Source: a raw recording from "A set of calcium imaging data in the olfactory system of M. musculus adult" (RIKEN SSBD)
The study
The authors use two-photon GCaMP imaging in living adult mice to record sensory neuron cell bodies, their axon terminals in olfactory bulb glomeruli, and mitral/tufted cells, comparing activity during nasal airflow and during odors.

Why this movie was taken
It is one of a series of repeated trials at different airflow rates (50, 100 and 300 among those listed). This is trial 3 at rate 300 (probably mL/min), field anterior1, showing olfactory sensory neuron axon terminals in glomeruli. The GCaMP variant is not recorded. Both panels show the same 509 x 509 µm field (1.99 µm per pixel). Left: fluorescence in gray, fixed contrast, lightly smoothed. Right: dF/F against the mean of 0-9 s, blurred by 4 µm: black no change, red +12%, yellow +32%, white +60% or more, blue -10%, cyan -20%. There are 104 frames, 0.429 s apart, from 0.0 to 44.2 s, as a 3-frame running mean. Stimulus times are not recorded; an onset near 13 s is only inferred from other trials of the series, and the end is unknown. Motion and bleaching are not corrected. The scan is too slow to resolve sniffs; fast flicker or banding may be aliasing.

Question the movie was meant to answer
Does nasal airflow at this rate change calcium signals in the sensory axon terminals, and if so when and in which glomeruli?

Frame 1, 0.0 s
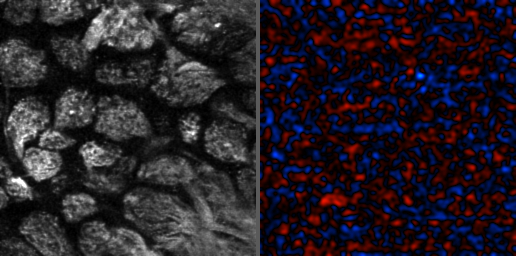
The olfactory sensory axons are at rest here, with calcium near baseline in their terminals. Each rounded territory is a glomerulus, where axons from neurons sharing one odorant receptor type converge onto mitral, tufted and periglomerular dendrites. GCaMP fills the presynaptic side, giving the fine-grained neuropil. The dark gaps are probably juxtaglomerular cell bodies and other unlabelled tissue, and the streaming fibres at one corner are probably olfactory nerve bundles running toward their targets.

When a sensory neuron fires, spikes open voltage-gated calcium channels in its terminals, driving glutamate release; GCaMP reports that calcium, and periglomerular GABA and dopamine can restrain it. In other work, many of these neurons also respond to mechanical pressure, apparently through the same cAMP cascade that odors use. Airflow could therefore excite some glomeruli without an odor, and this trial tests which ones. Trace odorants in the air or altered sniffing could contribute.

Glomeruli differ in resting brightness, but that mixes axon density, expression and resting calcium, so it does not rank activity. The dF/F mottling ignores glomerular borders, as noise or slight motion would. One weak rise overlaps the edge of a small glomerulus, perhaps spontaneous activity, but a single frame cannot establish that.

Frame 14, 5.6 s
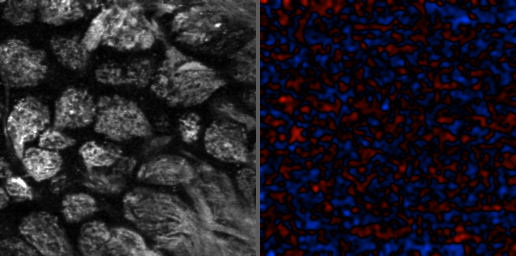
The sensory axons stay at rest: no glomerulus sustains a calcium rise or fall over these 5.6 s, and the resting pattern of terminal fluorescence is unchanged. That does not mean the neurons are silent. In other work they fire spontaneously, and because thousands of them converge on one glomerulus, unsynchronised spikes would average into a steady calcium level. A whole glomerulus should brighten only when many of its axons are driven together.

The weak rise by the small glomerulus noted earlier fades within about 2 s, and the small isolated glomerulus shows a similarly faint patch around 4-5 s that is gone by 5.6 s. Either could be a brief spontaneous or breathing-linked burst, but neither clearly exceeds the background flicker. The broader rises and falls cross glomeruli and gaps alike, so slight motion or aliased breathing explains them better than receptor-specific input.

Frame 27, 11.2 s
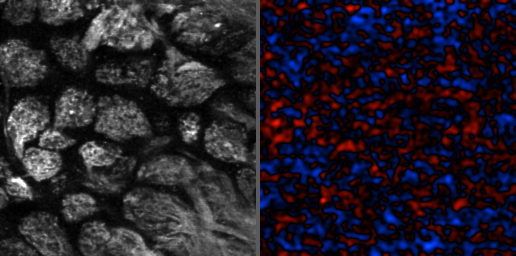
The sensory axons remain at rest, with no glomerulus showing a strong or lasting calcium rise before the inferred airflow onset near 13 s. The best candidate for a real change is a small fall: the large, bright glomerulus near the upper edge dims by about 4% from about 8.6 to 10.3 s, and the drop is breaking up by 11.2 s. It roughly fits that glomerulus, so its axons may briefly have fired less, or periglomerular GABA or dopamine may have reduced calcium entry into their terminals. The fall is under twice that glomerulus's resting scatter, however, so chance or a slight change in depth could also produce it, and other weak falls nearby cross borders.

A faint rise at the upper edge of a small bright central glomerulus lasts from about 9.4 to 11.2 s. It averages only about 3% over the glomerulus, so noise is at least as likely as synchronous firing; the tissue shows no sideways shift above about 0.2 µm that could explain it. The weak rises across the middle of the field at 6.4-7.3 s span several glomeruli and gaps, which argues against receptor-specific input.

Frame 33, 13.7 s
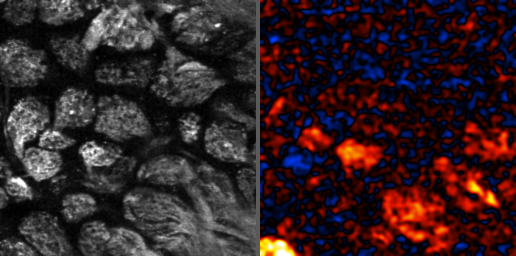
A subset of glomeruli is now being driven: their sensory axons fire together and calcium enters the terminals, first clearly at 13.3 s and stronger by 13.7 s. The dim corner glomerulus responds most (about 60% in its brightest part). Two bright patches of fine neuropil in a rounded territory beside the nerve bundles rise by about 25%, and the small bright central glomerulus, its small neighbour, the large striated glomerulus and one toward the side edge rise less. The patches are probably terminals, because the nerve bundles beside them do not change measurably. These rises largely respect glomerular borders while many neighbours stay flat, so receptor-specific input fits better than motion. The timing matches the inferred airflow onset, but pressure-evoked cAMP signalling cannot be separated from trace odorants. Averaging and scan timing blur the order of onset.

One bright glomerulus near the small pair is dim by about 5%. Most of that dip, about 4%, was present before 13 s, so airflow-driven inhibition is uncertain. The upper glomerulus's earlier fall did not simply end: it returned at 11.6-12.4 s, then faded.

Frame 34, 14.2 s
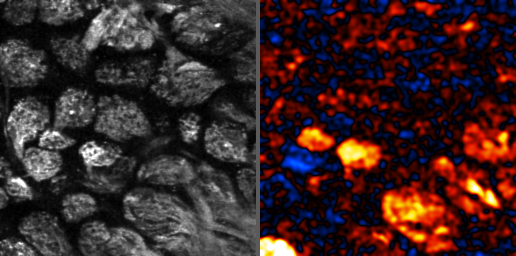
The driven sensory axons keep loading their terminals with calcium, and the response grows mainly within the glomeruli already recruited. The small central glomerulus reaches roughly 30-45%, its small neighbour and the large striated glomerulus about 20-30%, while the side-edge glomerulus rises less and the corner one is at the top of the scale. Most neighbours stay flat, so recruitment still looks receptor-specific. Continued firing probably adds calcium faster than terminals clear it, but the three-frame averaging could turn an abrupt onset into this ramp.

The two patches beside the nerve bundles reach about 40%, nearing 60% at their brightest. The bundles themselves do not brighten measurably, so the signal belongs to local neuropil, probably terminals occupying only part of their glomerulus. Calcium is also patchy inside the striated glomerulus, perhaps reflecting uneven terminal density.

The dimmed glomerulus beside the small pair falls further, from about 5% to 8-9% below baseline, as its neighbours rise. Reduced spontaneous firing, or GABA or dopamine released by periglomerular cells, may be contributing; the deepening fits airflow, although the earlier start still complicates that reading.

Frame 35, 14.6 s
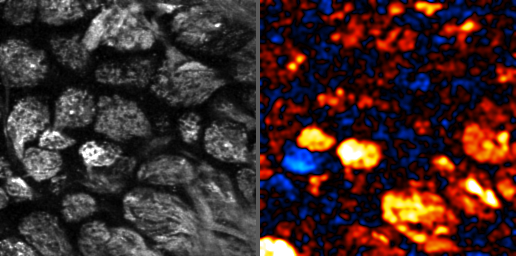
The driven sensory axons are still accumulating terminal calcium. The brighter part of the small central glomerulus now reaches about 60% and also brightens visibly in raw fluorescence, while its small neighbour climbs to roughly 40%. The striated and side-edge glomeruli strengthen more modestly, and a small glomerulus at the edge of the field, beside the two bright patches, begins to rise. A sudden step blurred by three-frame averaging should have levelled off by about now, so this further growth favours a real build-up: continued firing outpacing calcium clearance, plus GCaMP's own slow rise.

The glomerulus beside the small pair dims further, to roughly 15% in places, as its neighbours rise. A fall below baseline implies its terminals held some resting calcium, probably from spontaneous firing. The steep drop began as the driven glomeruli rose, so airflow is probably deepening the small earlier dip, through less firing at the nose or presynaptic GABA and dopamine inhibition; a depth shift remains possible.

Small patches in the upper field and along the upper borders of two mid-field glomeruli also climb on the same schedule as the driven glomeruli. The tissue shows no sideways shift above about 0.2 µm, so these are more likely small groups of recruited terminals than motion.

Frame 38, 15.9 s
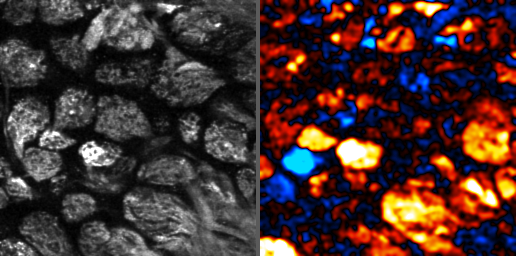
The driven terminals are nearing a plateau while the suppressed glomerulus keeps losing calcium. The small central glomerulus and its neighbour gain little after 15.0 s, so calcium entry and clearance probably now nearly balance, although the central one is at the top of the scale. The side-edge glomerulus lags, still filling in to about 30-35% at its brightest, and the small glomerulus at the edge of the field is slower still, at about 30% and climbing.

The glomerulus beside the small pair falls to about 20% below baseline or lower by 15.4 s, evenly and up to its border, and a small glomerulus nearby dims by roughly 10%. This makes real suppression likelier than a depth shift. Its slower course fits calcium draining from terminals after tonic firing drops. GABA or dopamine could also restrain entry, but in other work presynaptic inhibition acts mostly within a glomerulus, so adjacency to active ones is weak evidence.

In the upper field, discrete patches that rose with the driven glomeruli now sit beside others that began falling at about 15 s. The two kinds start at different times and no sideways shift above about 0.2 µm is present, so neighbouring groups of terminals responding in opposite directions fits better than tissue displacement, though a depth change is not excluded.

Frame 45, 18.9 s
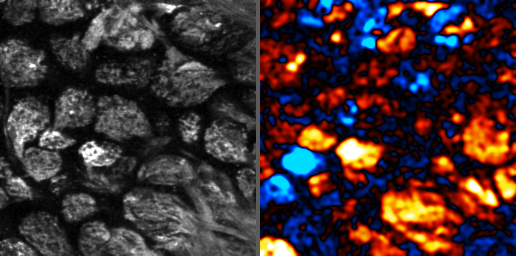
The driven axons have passed their peak and are sagging, while suppression deepens. The side-edge glomerulus slips after about 16.3 s to roughly 20-25%, the small neighbour eases to about 30%, the striated glomerulus drops from about 33% to 26%, and the brightest part of the central glomerulus shrinks. The corner glomerulus is only just at the top of the scale now. The small edge glomerulus runs late: it peaks at about 17.6 s, near 40%, some 2 s after the others. This suggests sustained drive with adaptation, probably calcium-calmodulin feedback on the cAMP-gated channels or presynaptic inhibition. Many other glomeruli stay near baseline, so bleaching alone is unlikely.

The strongly suppressed glomerulus is past the scale's 20% limit, at about 40% below baseline in raw fluorescence, and the small bright one nearby falls from about 10% to near 20% by 18.5 s, fairly evenly within its border. Two glomeruli losing calcium at different rates fits reduced tonic firing in separate receptor populations, though local inhibition remains possible.

The large glomerulus above the small neighbour rises weakly and fades after 17.2 s, too faintly to call recruitment. In the upper field the raised patches hold while the dimmed ones keep deepening, so they do not behave as the two sides of one shifted border.

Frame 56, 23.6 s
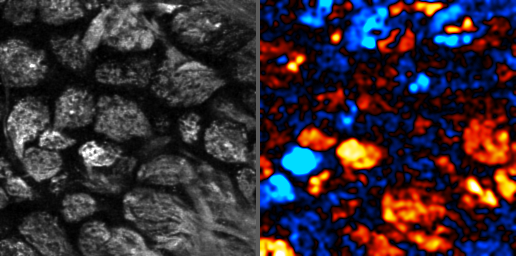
The driven sensory axons are losing terminal calcium together, slowly to about 22.7 s and then faster by 23.6 s. In that last step the corner glomerulus drops partly below the top of the scale, the brightest part of the central one falls from about 55-60% to 40-45%, and the striated and side-edge glomeruli and small neighbour slip to roughly 15-25%. The earlier sag cost most driven glomeruli about a quarter to a third of their peak over 7 s, which adaptation probably explains. The shared later drop suggests common input is weakening: airflow may be ending, though its end is unrecorded and a breathing change could contribute. Rises still well above baseline would fit calcium clearance and GCaMP decay taking seconds.

The two suppressed glomeruli do not rebound; they have settled at about 40% and 27% below baseline in raw fluorescence. Their axons probably have not regained tonic firing, or inhibition is still in force. The two patches beside the nerve bundles ease more slowly than the rest. In the upper field the dimmed patches broaden, while the raised ones hold until the same late drop in drive begins.

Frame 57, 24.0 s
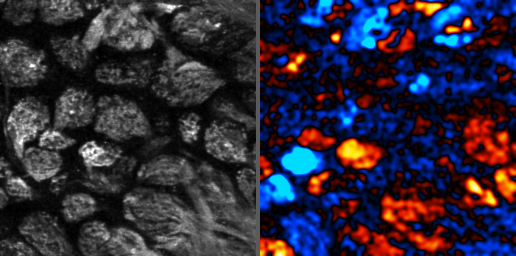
The driven sensory axons keep losing terminal calcium, and the fall now reaches every recruited territory. In one step the brightest part of the central glomerulus drops from about 45% to 30-35%, the striated and side-edge glomeruli slip to roughly 10-15%, and the corner one falls well off the top of the scale. The two patches beside the nerve bundles, which had faded slowly, also ease to about 30-50%. The nerve bundles themselves show no measurable change, so the movie does not report spiking upstream of the terminals. Still, glomeruli with separate receptors falling within the same second points to loss of a shared drive. Airflow has therefore probably stopped or weakened, with the remaining signal reflecting slow calcium clearance and GCaMP decay.

The two suppressed glomeruli stay at their floor, with no recovery yet in raw fluorescence. Several undriven glomeruli slide a few percent below baseline together within this one step. Bleaching is too gradual for that; a brief loss of tonic firing as airflow ends, or an optical change such as a shift in depth or blood volume, would fit better.

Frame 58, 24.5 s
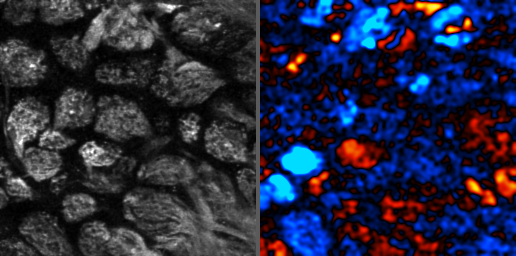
The driven sensory axons are close to resting calcium again, and the fall is shared by almost every recruited glomerulus. The brightest part of the central glomerulus drops from about 30-35% to 20%, the striated and side-edge ones break into patches near 10% or less, the small neighbour is at baseline, and the corner one falls to roughly 10-15%. The central response has lost well over half its size in under 2 s, which fits terminals pumping calcium out, with GCaMP unbinding, after most of the drive has gone.

The two patches beside the nerve bundles now fall too, to about 15-30%, yet stay above most of the glomeruli. The small edge glomerulus, about 15% up, also lags. These terminals started from high levels and may clear calcium more slowly or belong to different receptor populations.

The two suppressed glomeruli have not yet recovered, even as excitation ends: raw fluorescence still puts them about 42% and 27% below baseline. Lingering inhibition or slow return of tonic firing could explain this. A large lower glomerulus is also weakly down, about 10%, across its territory, having dropped over the same second that drive was lost, so a real off-response is possible alongside a general optical change.

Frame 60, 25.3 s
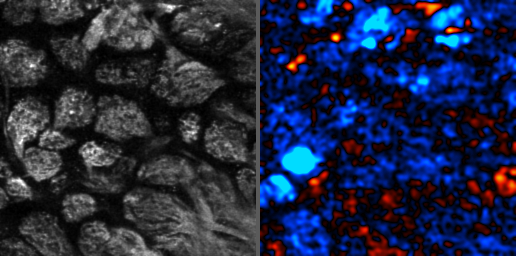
The driven terminals have now cleared most of their extra calcium: the small central glomerulus falls to baseline within noise, the striated and side-edge glomeruli break up into near-noise, and the corner glomerulus is down to less than 10%. The loss is slowing as baseline nears, as expected when pumps and exchangers remove residual calcium after the drive has gone. The small neighbour overshoots, to about 8% below baseline, so its axons may briefly fire less than at rest.

Both patches beside the nerve bundles drop together to about 5%. The small edge glomerulus is the exception: it still holds about 10-15%, so its terminals clear more slowly or part of that population is still active.

The suppressed terminals begin to refill as excitation collapses. Raw fluorescence brings the larger glomerulus from about 42% to 38% below baseline within the last second, although it remains beyond the scale's limit, and the small bright one from about 27% to 20%. Recovery starting with the loss of drive ties the suppression to airflow. In the upper field the raised patches are fading with the driven glomeruli while the dimmed ones stay down, which a fixed tissue shift would not do.

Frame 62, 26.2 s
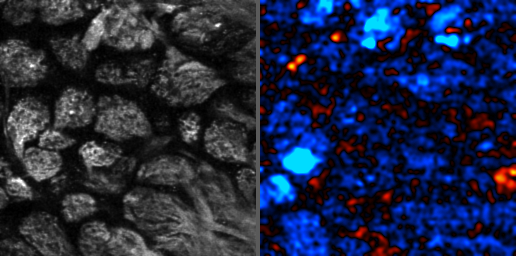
The sensory axons are essentially free of their excess calcium, so the excitatory phase is over in nearly all recruited glomeruli. The corner and central glomeruli keep only noise-level patches, and the striated one slips a few percent below baseline. The small neighbour, the upper glomerulus and the large lower one sit about 10% below baseline. This undershoot appeared within about 2 s of the drive ending, too fast for bleaching. It may be a brief loss of tonic firing, but gaps between glomeruli dim too, so an optical change such as blood volume or depth probably contributes.

The small edge glomerulus is the exception: its upper rim holds at about 20-30%, close to its level during the plateau, while its lower part, which rose much more, has emptied. A distinct group of axons there may still be firing.

The larger suppressed glomerulus still reads at the scale's limit, but raw fluorescence shows it refilling, from about 38% to 33% below baseline; the small bright one gains little more. Suppression outlasting excitation weakens the idea that active neighbours maintain it; slowly returning tonic firing fits better, with optical change possibly contributing.

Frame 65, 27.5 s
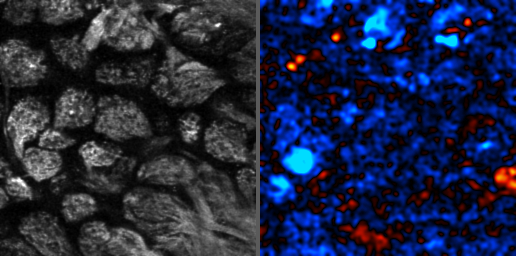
The sensory axons that airflow had driven stay at or slightly below resting calcium, while the suppressed ones continue to recover. Raw fluorescence brings the larger suppressed glomerulus from about 33% to 27% below baseline between 26.2 and 27.0 s, after which it pauses, and its rim now rises above the scale's limit. The small bright one nearby eases to about 15%. The large lower glomerulus, previously about 10% down, also moves toward baseline. Recovery in several territories fits tonic firing returning and refilling terminals with calcium, and argues against bleaching as the explanation for these dips, since bleaching should not reverse within seconds. A general optical change that is also relaxing could still contribute.

The upper rim of the small edge glomerulus does not decay: its brightest part holds at roughly 25-30% while the rest stays near baseline. Persistent firing in that group of axons remains plausible. In the upper field most raised patches have gone with the driven glomeruli, but the dimmed ones remain as deep as before. They behave like slowly recovering suppressed terminals rather than one edge of a displaced border.

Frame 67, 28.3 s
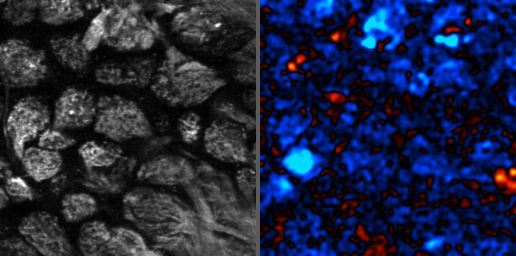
The sensory axons stay in their post-airflow state, with no new glomerulus recruited and those driven earlier at or a few percent below resting calcium. Recovery of the suppressed populations is uneven. The small bright glomerulus keeps easing, its remaining dip now mostly nearer 10-15%, as returning tonic firing would produce; it has regained more than half of what it lost. The larger one barely gains, holding about 26% below baseline in raw fluorescence, so its refilling has slowed after the earlier steps. Different rates would fit separate receptor populations regaining firing independently, though the larger one also started from a deeper dip. The small neighbour's undershoot is nearly closed.

The upper rim of the small edge glomerulus still holds about 25-30% in its brightest parts but breaks into patches by 28.3 s. Its persistent firing may be starting to wane. A weak rise returns along the upper border of a mid-field glomerulus while its interior stays flat, too small and local to show renewed recruitment.

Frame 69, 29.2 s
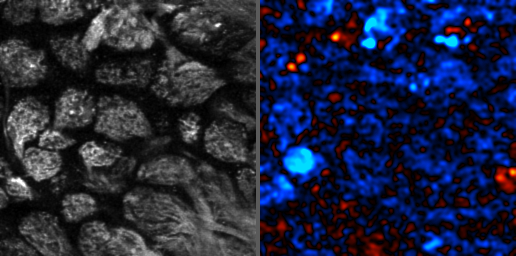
The larger suppressed glomerulus goes on slowly regaining terminal calcium, about 5 s after the driven axons began their fast fall. Raw fluorescence moves from about 26% to 24% below baseline between 28.3 and 29.2 s, and its interior becomes mottled as patches rise above the scale's 20% limit, while its outline barely shrinks. It has now recovered nearly half of its lost signal. Tonic firing slowly returning in that receptor population would refill its terminals this way; so would lingering presynaptic inhibition wearing off. The small bright glomerulus nearby keeps only a patchy dip near 10%, so it remains ahead.

The driven glomeruli stay near resting calcium, mostly a few percent below. The small edge glomerulus remains raised at its rim but patchy, mostly nearer 20%, so its persistent signal may be waning slightly. The rise on the mid-field glomerulus's upper border fades without its interior responding, so it was not recruitment.

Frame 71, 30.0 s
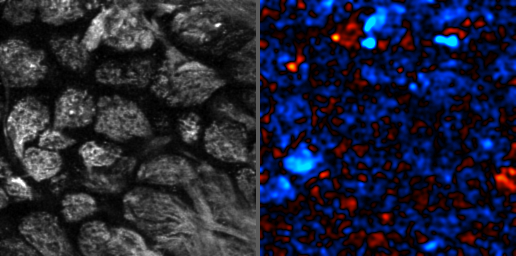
The larger suppressed glomerulus goes on regaining terminal calcium, and faster again. It changes little at 29.6 s, but by 30.0 s it has recovered just over half of its lost signal in raw fluorescence, with its upper part roughly 10-15% below baseline and only a central and lower core near the scale's 20% limit. Tonic spikes returning in this receptor population would refill its terminals gradually, as would fading presynaptic inhibition. The uneven pattern could reflect differences among its axons. The small bright glomerulus nearby stays patchily down by about 10%, so its earlier recovery has stalled for now and the two are converging.

The small edge glomerulus remains raised at its upper rim, now more evenly near 20%, without returning to baseline; residual firing is plausible. The driven glomeruli stay near rest. In the upper field the small dimmed patches persist although most of their raised neighbours have faded, which fits slow recovery of suppressed terminals better than displacement.

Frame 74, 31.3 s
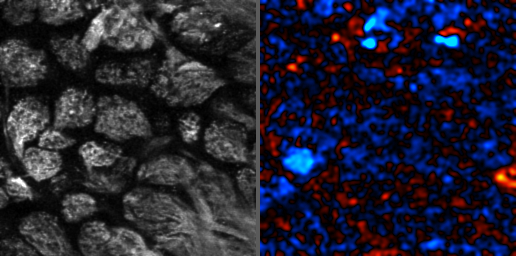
The suppressed sensory axons continue to regain terminal calcium, slowly and unevenly. In the larger glomerulus the lower core leaves the scale's 20% limit by 30.9 s, and the dip is then fairly even at about 15%, with no further rise by 31.3 s and no shrinking of its outline. The upper-part lead I noted at 30.0 s has evened out, so it probably did not reflect axons recovering at different rates. The small bright glomerulus resumes its recovery, its dip contracting to a patch nearer 10%, as returning tonic firing or fading presynaptic inhibition would produce. A neighbouring large glomerulus also loses a few percent of dimming, so slight drift may contribute a little to both.

The small edge glomerulus strengthens locally to about 30%, which weakens my suggestion that its signal was waning. Persistent firing or a shifted border could hold it up. The glomeruli driven earlier stay near rest.

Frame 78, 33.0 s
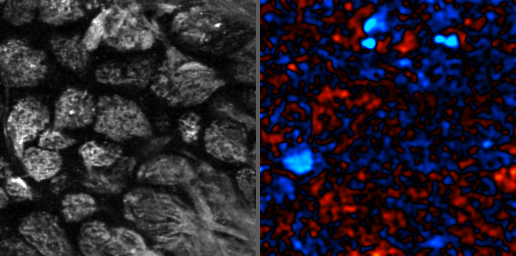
The suppressed sensory axons recover at different rates. The larger suppressed glomerulus pauses, staying about 15% below baseline across its territory through 33.0 s, while the small bright one nearby continues to refill and is now only about 5% down. Tonic firing in the larger population has probably returned only partly, or presynaptic inhibition lingers.

The small edge glomerulus loses some calcium, its bright rim easing from about 30% at 31.3 s to roughly 15-20% by 33.0 s, so the local strengthening at 31.3 s did not last. Waning residual firing would do this.

Weak rises of up to about 10% build from 32.2 s along the upper borders of two mid-field glomeruli and across the lower field. They cross gaps and form broad bands, as aliased breathing would, so they do not show new recruitment. The dimmed patches in the upper field persist, and the glomeruli airflow drove most strongly show no renewed response.

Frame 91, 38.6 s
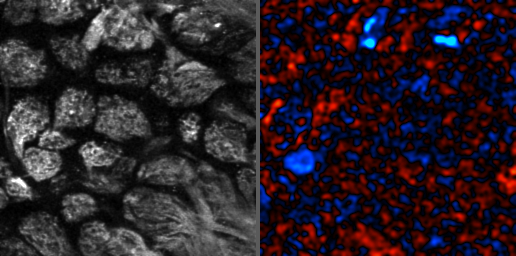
The suppressed sensory axons are still regaining terminal calcium, but far more slowly than the driven ones cleared theirs. The larger suppressed glomerulus eases from about 15% to roughly 10-12% below baseline, mostly between 33.9 and 37.8 s, and stays evenly dim up to its border. The small bright one reaches baseline by about 35 s. Excitation collapsed within about 3 s, so the larger glomerulus's suppression has outlasted it by more than 10 s. Clearance and GCaMP kinetics alone would struggle to explain that lag; tonic firing returning slowly in these receptor populations fits better, with lingering presynaptic inhibition or drift possible contributors.

The small edge glomerulus does not keep declining, as I suggested at 33.0 s: its rim climbs back to about 25% at 36.0 s, then eases again. Fluctuating residual firing in that group of axons could do this. One mid-field glomerulus stays weakly raised, unevenly and near noise, so recruitment is not established. The strongly driven glomeruli remain near rest.

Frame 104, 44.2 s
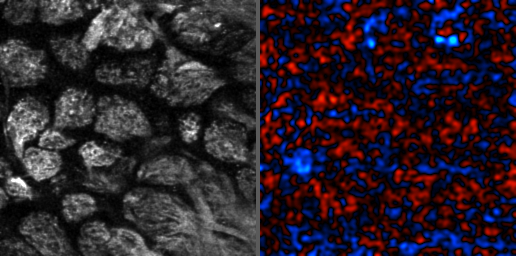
The sensory axons end the trial almost back at rest, but one receptor population stays partly suppressed. The larger suppressed glomerulus loses its even dimming by 40.3 s, yet stays patchily about 10% below baseline through 44.2 s, so its recovery has nearly stalled. About 20 s after excitation collapsed, slowly returning tonic firing or lingering inhibition remains plausible, but a dip of about 4% was present before 13 s and the tissue there has drifted by about 0.4 µm, so part of this residue may not be activity.

The small edge glomerulus fades from about 20% at the brightest part of its rim at 39.5 s to about 12% by 44.2 s, still slightly raised. Residual firing there is probably ending. The dimmed patches in the upper field recover about half to two thirds of their loss in these last seconds without a matching sideways shift, so they look like the slowest of the suppressed terminals, although a change in depth is not excluded. The mid-field glomerulus's weak rise disappears too, and the final bands cross borders, as aliasing would.

The strongly driven glomeruli show no rebound. Overall, this trial supports selective, reversible excitation near the inferred airflow period, plus slower suppression in a few glomeruli, without separating pressure from trace odorants.

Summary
Each glomerulus collects axon terminals from sensory neurons sharing one odorant receptor type; spikes admit calcium there, driving glutamate release, and GCaMP reports that calcium. The axons stayed near rest until about 13 s, apart from weak flicker and small dips. At 13.3 s a subset began firing together. By 14.6 s the brightest part of the small central glomerulus had risen about 60%, with smaller rises in its neighbour, the striated and the side-edge glomeruli, and the corner one off-scale. Two neuropil patches beside the nerve bundles rose as strongly, and a small edge glomerulus peaked late, at 17.6 s. The terminals held a plateau that lost a quarter to a third of its height by 22.7 s, probably through adaptation. Calcium fell quickly from 23.6 s and was near or slightly below baseline by 26.2 s, as expected once drive stops and terminals clear calcium. Meanwhile two glomeruli lost calcium, reaching about 40% and 27% below baseline in raw fluorescence, probably because tonic firing fell or presynaptic inhibition rose. They began to refill as excitation collapsed, at about 25 s, and were half recovered by about 30 and 28 s; the larger remained patchily about 10% down at 44.2 s.

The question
Yes for timing and place, not for cause. Terminal calcium changes in selected glomeruli at a time that fits airflow: excitation starts at 13.3 s, is strong at 14.6 s, collapses between 23.6 and 25.3 s, and is essentially gone by 26.2 s. The corner, central, small neighbouring, striated, side-edge and small edge glomeruli and the two patches are excited; the glomerulus beside the small pair and a small bright one nearby are suppressed. Rises filling individual glomeruli, with sideways shifts below about 0.6 µm, argue against motion. Two other trials at this rate repeat the onset, the same excited and suppressed glomeruli and the fall near 24 s. In single trials at rates 50 and 100 the onset is the same, but most of the rise is over by about 17 s and the main suppression is shallower (roughly 12-18%). In other work, airflow drives sensory axons in about half of glomeruli [PMC13116878]. Stimulus times are unrecorded, so pressure cannot be separated from trace odorants or altered breathing.

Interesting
1. Suppression starts to reverse when excitation ends but takes 10 s or more to close. Tonic firing may return slowly in those receptor populations, or presynaptic inhibition may linger. I am confident of the dips, which recur in other trials without the small pre-13 s dip, but unsure of the cause. Blocking GABA-B and D2 receptors would test inhibition; recording the neurons' cell bodies would test reduced firing.

2. Driven terminals hold calcium for about 10 s at this rate but only for a few seconds at the lower ones. Strong airflow may outlast adaptation, or the stimuli may differ in length. Confidence is moderate, because stimulus timing is unknown. Timed airflow steps of equal length, in normal and CNGA2-deficient mice, would test adaptation and the cAMP pathway.

3. Some responses occupy only part of a territory. The upper rim of the small edge glomerulus stays raised to about 40 s after its lower part empties, and small patches in the upper field rise or fall beside each other. The pattern recurs in the other trials at this rate, so chance drift is unlikely, but a depth change locked to airflow is not excluded. Mixed glomeruli with separate microdomains are known, though uncommon [PMC6265328]. Volumetric imaging with a calcium-insensitive red marker would separate the two.

